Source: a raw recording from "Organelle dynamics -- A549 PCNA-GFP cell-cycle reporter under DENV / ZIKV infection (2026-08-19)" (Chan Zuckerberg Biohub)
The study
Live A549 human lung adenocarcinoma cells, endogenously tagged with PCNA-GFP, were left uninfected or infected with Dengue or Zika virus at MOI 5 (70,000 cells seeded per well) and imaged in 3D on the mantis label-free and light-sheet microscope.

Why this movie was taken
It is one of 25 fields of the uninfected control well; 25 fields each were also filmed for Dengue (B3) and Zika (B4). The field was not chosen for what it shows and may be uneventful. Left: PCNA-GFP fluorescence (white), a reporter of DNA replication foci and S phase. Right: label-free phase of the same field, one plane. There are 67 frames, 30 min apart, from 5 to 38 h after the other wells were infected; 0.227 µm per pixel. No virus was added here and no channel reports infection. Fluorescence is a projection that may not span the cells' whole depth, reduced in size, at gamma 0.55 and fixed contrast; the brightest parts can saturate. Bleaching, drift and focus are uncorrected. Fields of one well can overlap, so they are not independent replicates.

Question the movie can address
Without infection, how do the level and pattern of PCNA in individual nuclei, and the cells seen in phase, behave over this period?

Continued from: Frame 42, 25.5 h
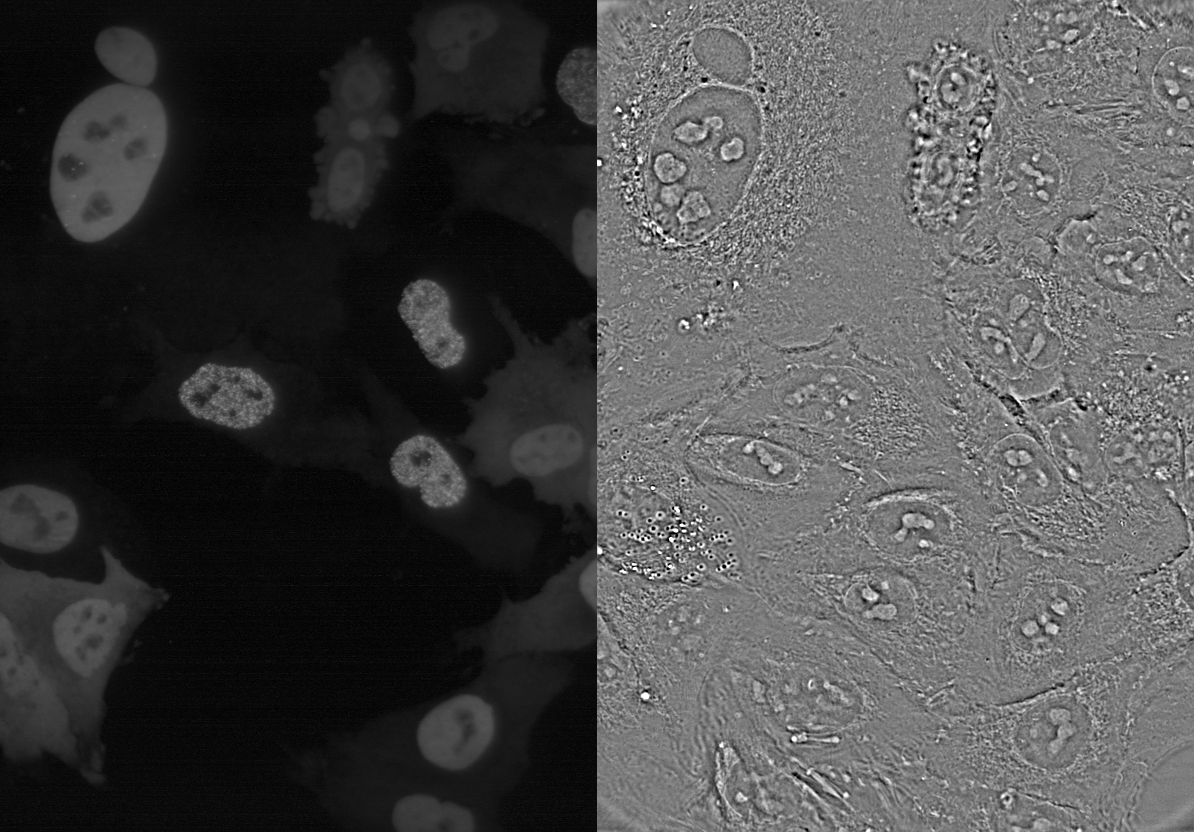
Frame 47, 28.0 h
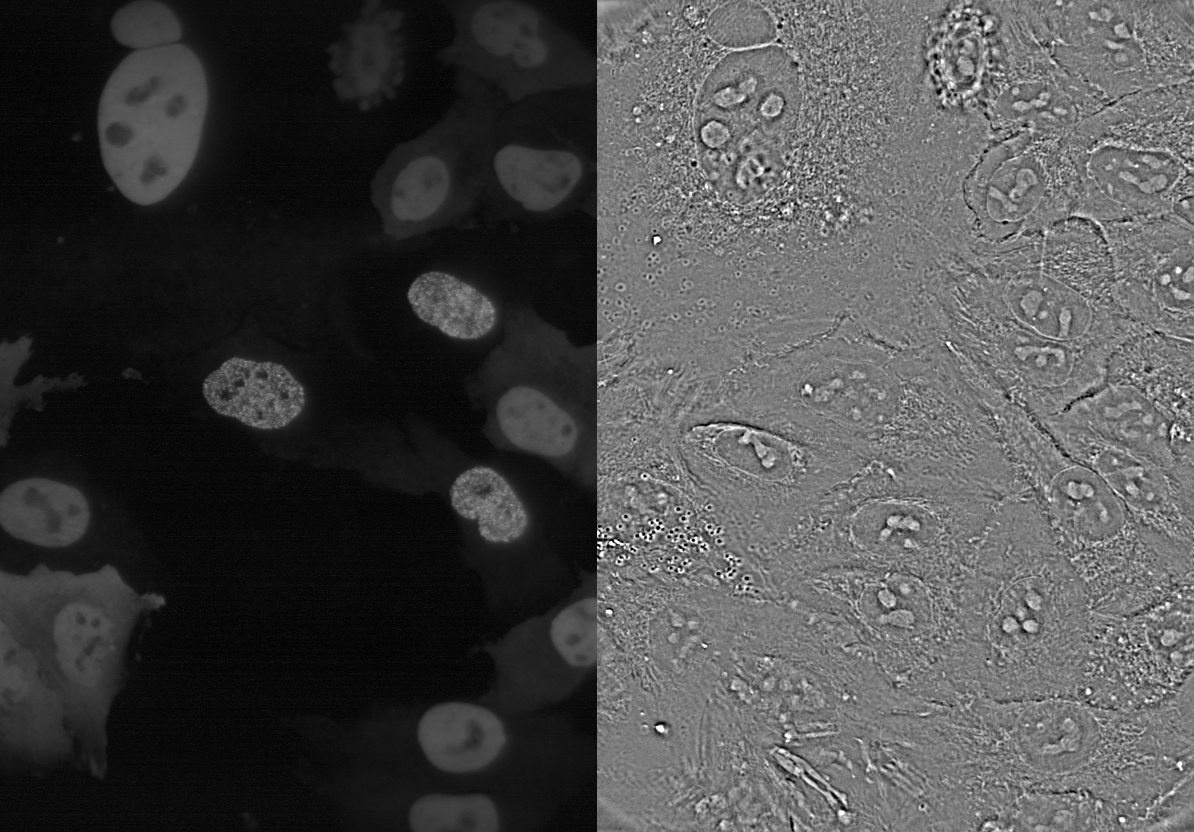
The sister cells from the oval nucleus leave mitosis at strikingly different speeds. By 26.5 h the lower one has shed its blebs and pulled away. It is flat by 28.0 h, with a smooth nucleus showing nucleoli and PCNA well above its cytoplasm, consistent with early G1. The other stays compact and blebbing 5 h after division. Its nucleus stood out in PCNA until 26.0 h, but by 26.5 h little nuclear contrast remains. A leaky envelope is possible, though a rounded, moving cell can also blur the signal. It may be failing to relax cortical contractility; early death is possible but not shown.

The replicating sisters and their neighbour keep fine, dense foci 6 to 7 h into S, without clear coarsening. The neighbour's waist disappears by 26.5 to 27.0 h without interrupting replication, so the deformation was reversible, consistent with transient squeezing.

The binucleate cell remains smooth and unrounded about 7.5 h after its foci faded, exceeding the G2 of most cells followed here. Its very large main nucleus suggests polyploidy, which might delay mitosis, but arrest is unproven.

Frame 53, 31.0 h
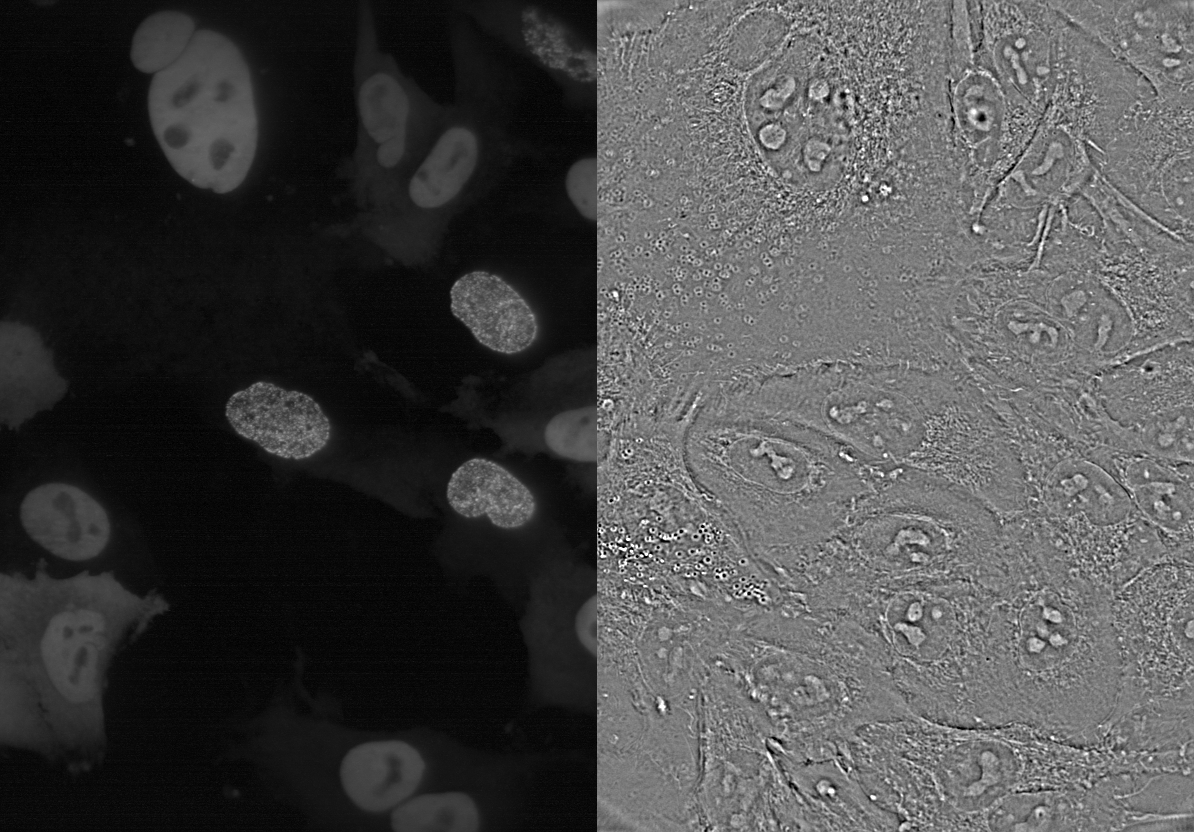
The slow sister from the oval nucleus finally leaves its mitotic state and survives. It blebs until 29.5 h, then sends out a ragged sheet at 30.0 h and by 30.5 h is a long, flat cell with PCNA above cytoplasmic level in its nucleus. Spreading took under an hour after about 7 h of blebbing, suggesting cortical tension was released in a switch-like way. A small PCNA-bright body sits against the main nucleus at 30.0 h and remains at 31.0 h as a lobe behind a cleft. It could be a micronucleus or a deep lobe, and hints that chromosomes or the envelope were not packaged cleanly after division. The other sister remains smooth and unlobed, consistent with G1 about 8 h after division.

The replicating sisters and their neighbour, 9 to 10 h into S, keep dense foci but gain brighter rims, and dark nucleolar areas become less distinct. They are probably moving toward mid S, with forks in peripheral and perinucleolar chromatin.

The cell that flattened at the upper edge by 25.0 h carries foci by 29.0 h, so it probably entered S after a short G1.

The binucleate cell stays smooth and unrounded over 10 h after its foci faded; a prolonged G2 looks likelier, though its cause is unknown.

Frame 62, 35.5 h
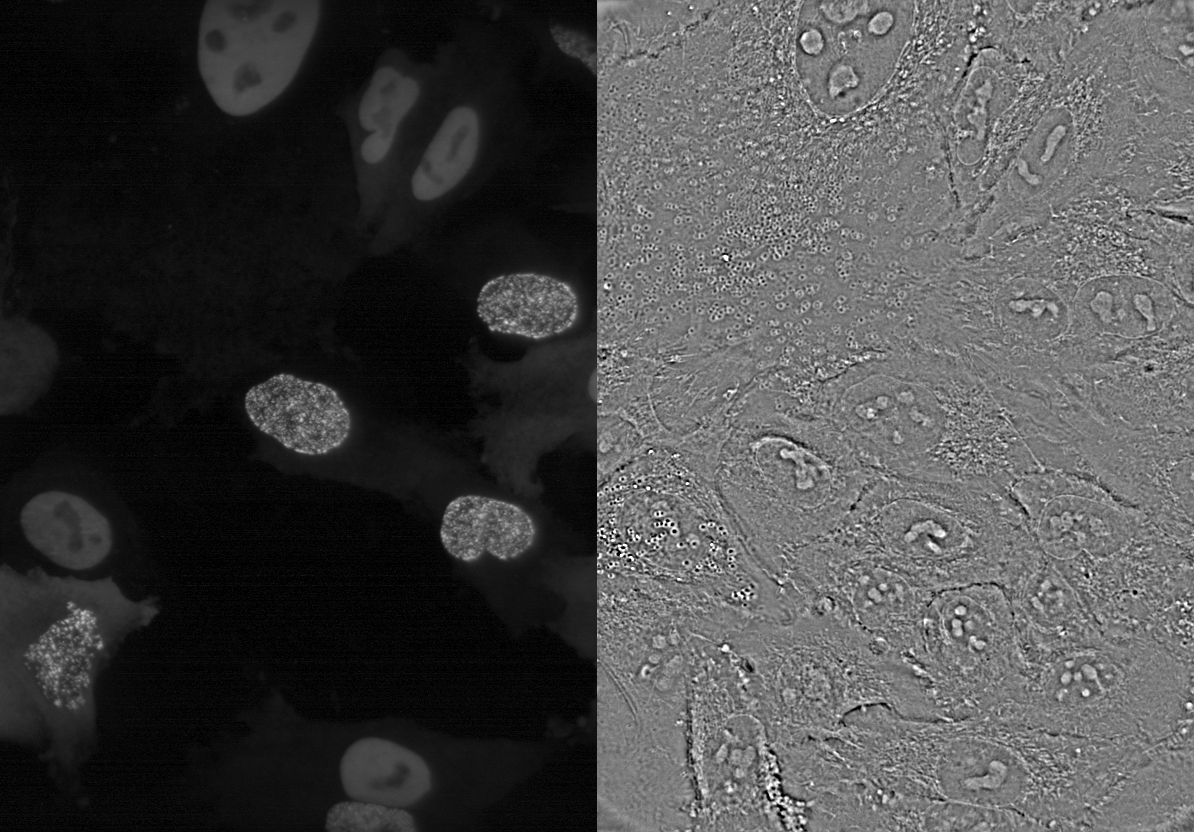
Two more nuclei load PCNA as G1 ends. At the lower edge, a nucleus that is smooth at 33.0 h is speckled by 33.5 h; it is one of the daughters born near 18.5 h, so its G1 lasted about 15 h, and its sister stays smooth. In the lower spread cell with abundant cytoplasmic PCNA, a daughter of the indented-nucleus cell born near 22.5 h, the nucleus stays largely even until about 35.0 h. By 35.5 h it holds bright, irregular foci with little even pool between them. S entry after about 13 h of G1 is likely, since other entries here also appeared within one frame; damage-linked loading is not excluded. The cell remains flat with nucleoli, so this is not mitosis.

The replicating sisters and their neighbour brighten and coarsen their foci and rims, consistent with mid S. At 13.5 to 14.5 h they lag the oval and uppermost nuclei, which finished in about 15 and 14 h.

Two cells without detectable PCNA divide: one contracts with retraction fibres at 33.0 h, the other shows a metaphase-like plate at 33.5 h, and four smaller nuclei later replace the two. The binucleate cell's main nucleus stays smooth 15 h after its foci faded.

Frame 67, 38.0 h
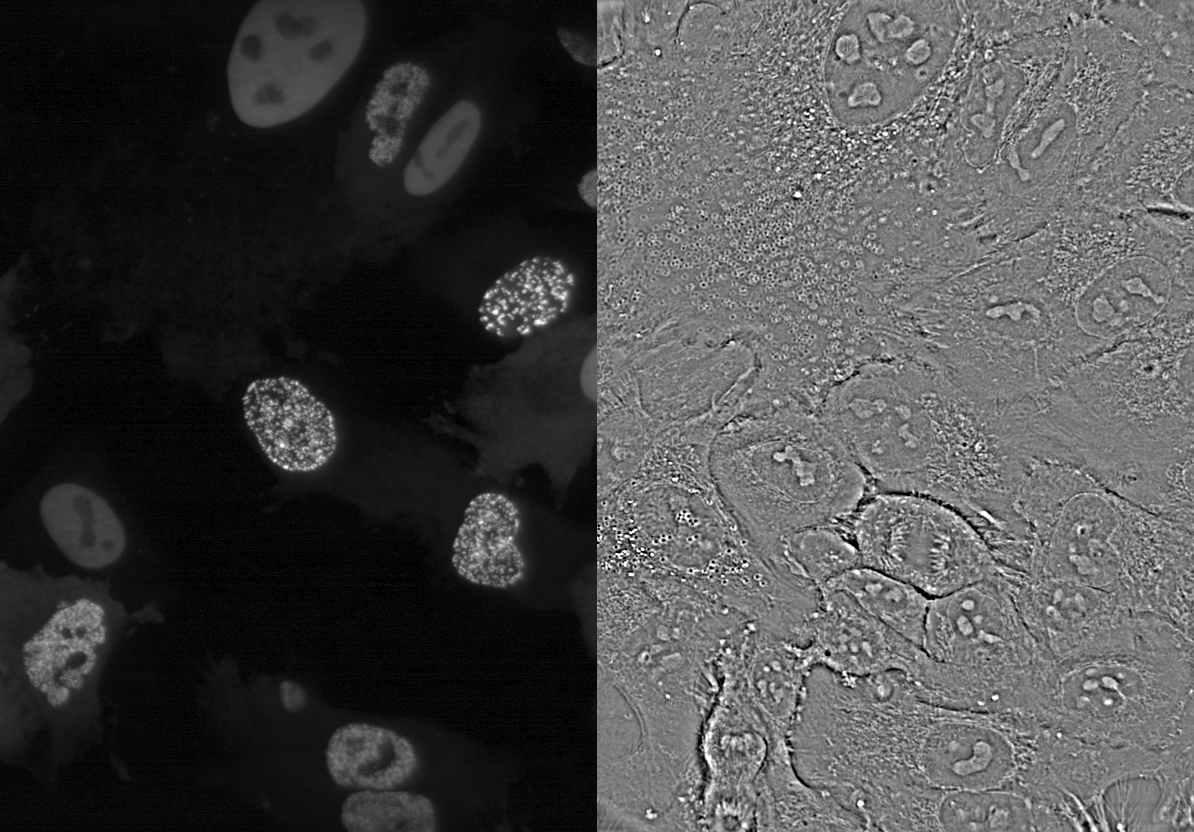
Replication starts in two more nuclei and turns late in another. The lobed nucleus of the upper pair, the sister that blebbed for hours, is smooth at 36.0 h, speckled at 36.5 h and densely filled with PCNA foci by 38.0 h, after about 13.5 h of G1. Foci fill both its lobes, so the small lobe holds replicating chromatin. Its sister, which spread first, stays even. At the lower edge, the smooth nucleus fires its origins by 37.5 h, about 4 h after its own sister and 19 h after their birth. The spread cell's irregular foci become finer and more numerous around dark nucleoli, as expected in early S.

The three long-replicating nuclei all coarsen, the uppermost fastest: by 38.0 h it holds separate, bright clusters, consistent with late S after roughly 16 h.

Among cells without detectable PCNA, one rounds by 37.0 h and has probably divided by 37.5 h. Another retracts at 37.5 h and shows two separated chromosome bands at 38.0 h, consistent with anaphase. The binucleate cell's main nucleus ends the movie smooth, over 17 h after its foci faded, without mitosis. The smooth nucleus in the vesicle-filled cell at the side has shown neither foci nor mitosis since 5.0 h, so it may be out of cycle.

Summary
A549 cells load PCNA onto replication forks in S phase and release it when the forks finish. At mitosis PCNA spreads through the cell, and daughters re-import it as their nuclei re-form. This unsynchronised population showed all of these steps. At 5.0 h many nuclei held foci; two G1 nuclei entered S by 5.5 and 6.5 h and finished near 20.5 h, giving S phases of about 15 and 14 h. Foci generally coarsened, then gave way to an even pool, often within 30 to 60 min. Most followed G2 phases lasted about 2 to 7 h. PCNA-positive divisions occurred near 11 to 12.5, 17.5 to 18.5 and 22 to 24.5 h. G1 varied most: sisters born by 11.5 h entered S after about 5.5 and 10 h, those born near 18.5 h after about 15 and 19 h, while those born near 12.5 h entered almost together near 21 h and were still replicating at 38.0 h. A binucleate cell finished S near 20.5 h and was never seen to divide, and one vesicle-filled cell kept a smooth nucleus from 5.0 to 38.0 h. Cells without detectable PCNA also divided, including one in anaphase at 38.0 h.

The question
The movie answers the question partly. Individual PCNA levels and patterns change in ordered, repeated ways, and most followed uninfected cells keep cycling to the end. Dense foci at 5.0 h, the even pool after S together with blebbing newborn daughters at 13.0 h, late clusters and early G1 nuclei at 19.0 h, fine foci at 25.5 h and coarser foci in the same lineage at 38.0 h show this. Phase shows rounding, cleavage, spreading and increasing crowding. Timing is less secure: cells cross the field edges, few complete cycles can be followed, and smooth nuclei need history to separate G1 from G2. PCNA intensity is not calibrated, and bleaching could contribute to the slow dimming of smooth nuclei. One field gives no estimate of well-to-well variation or of virus effects.

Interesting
1. Two cells stopped advancing without virus. The binucleate cell replicated in step in two unequal nuclei, then its main nucleus stayed smooth for over 17 h. It may be held in G2, or may have skipped mitosis into a tetraploid G1-like state, as other human cells do after G2 damage [PMC12316910]. The vesicle-filled cell stayed smooth for 33 h and may be quiescent or senescent. The delays are clear; their causes are not. Cyclin B1 or a FUCCI reporter, DNA content and p21 and p53 staining would distinguish these.

2. One daughter of the oval-nucleus cell blebbed for about 7 h and lost nuclear PCNA contrast for a time, then spread within an hour with a lobed nucleus. Yet it entered S at 36.5 h, before its promptly spreading sister. Faulty chromosome packaging, unequal cortical contractility or adhesion are possible. The difference is well supported, the mechanism a guess. Chromatin, lamin and myosin reporters and ROCK inhibition would test it.

3. Sisters could differ in G1 by about 4 to 5 h or enter S together, so birth time alone does not set entry. The synchronous sisters then took about 17 h without finishing, against 14 and 15 h for two fully timed S phases and at least 15.5 h for a third. Crowding, light exposure or replication stress might slow forks. My confidence in real slowing is low to moderate; DNA fibre assays, γH2AX staining and reduced-light controls across many cells would test it.

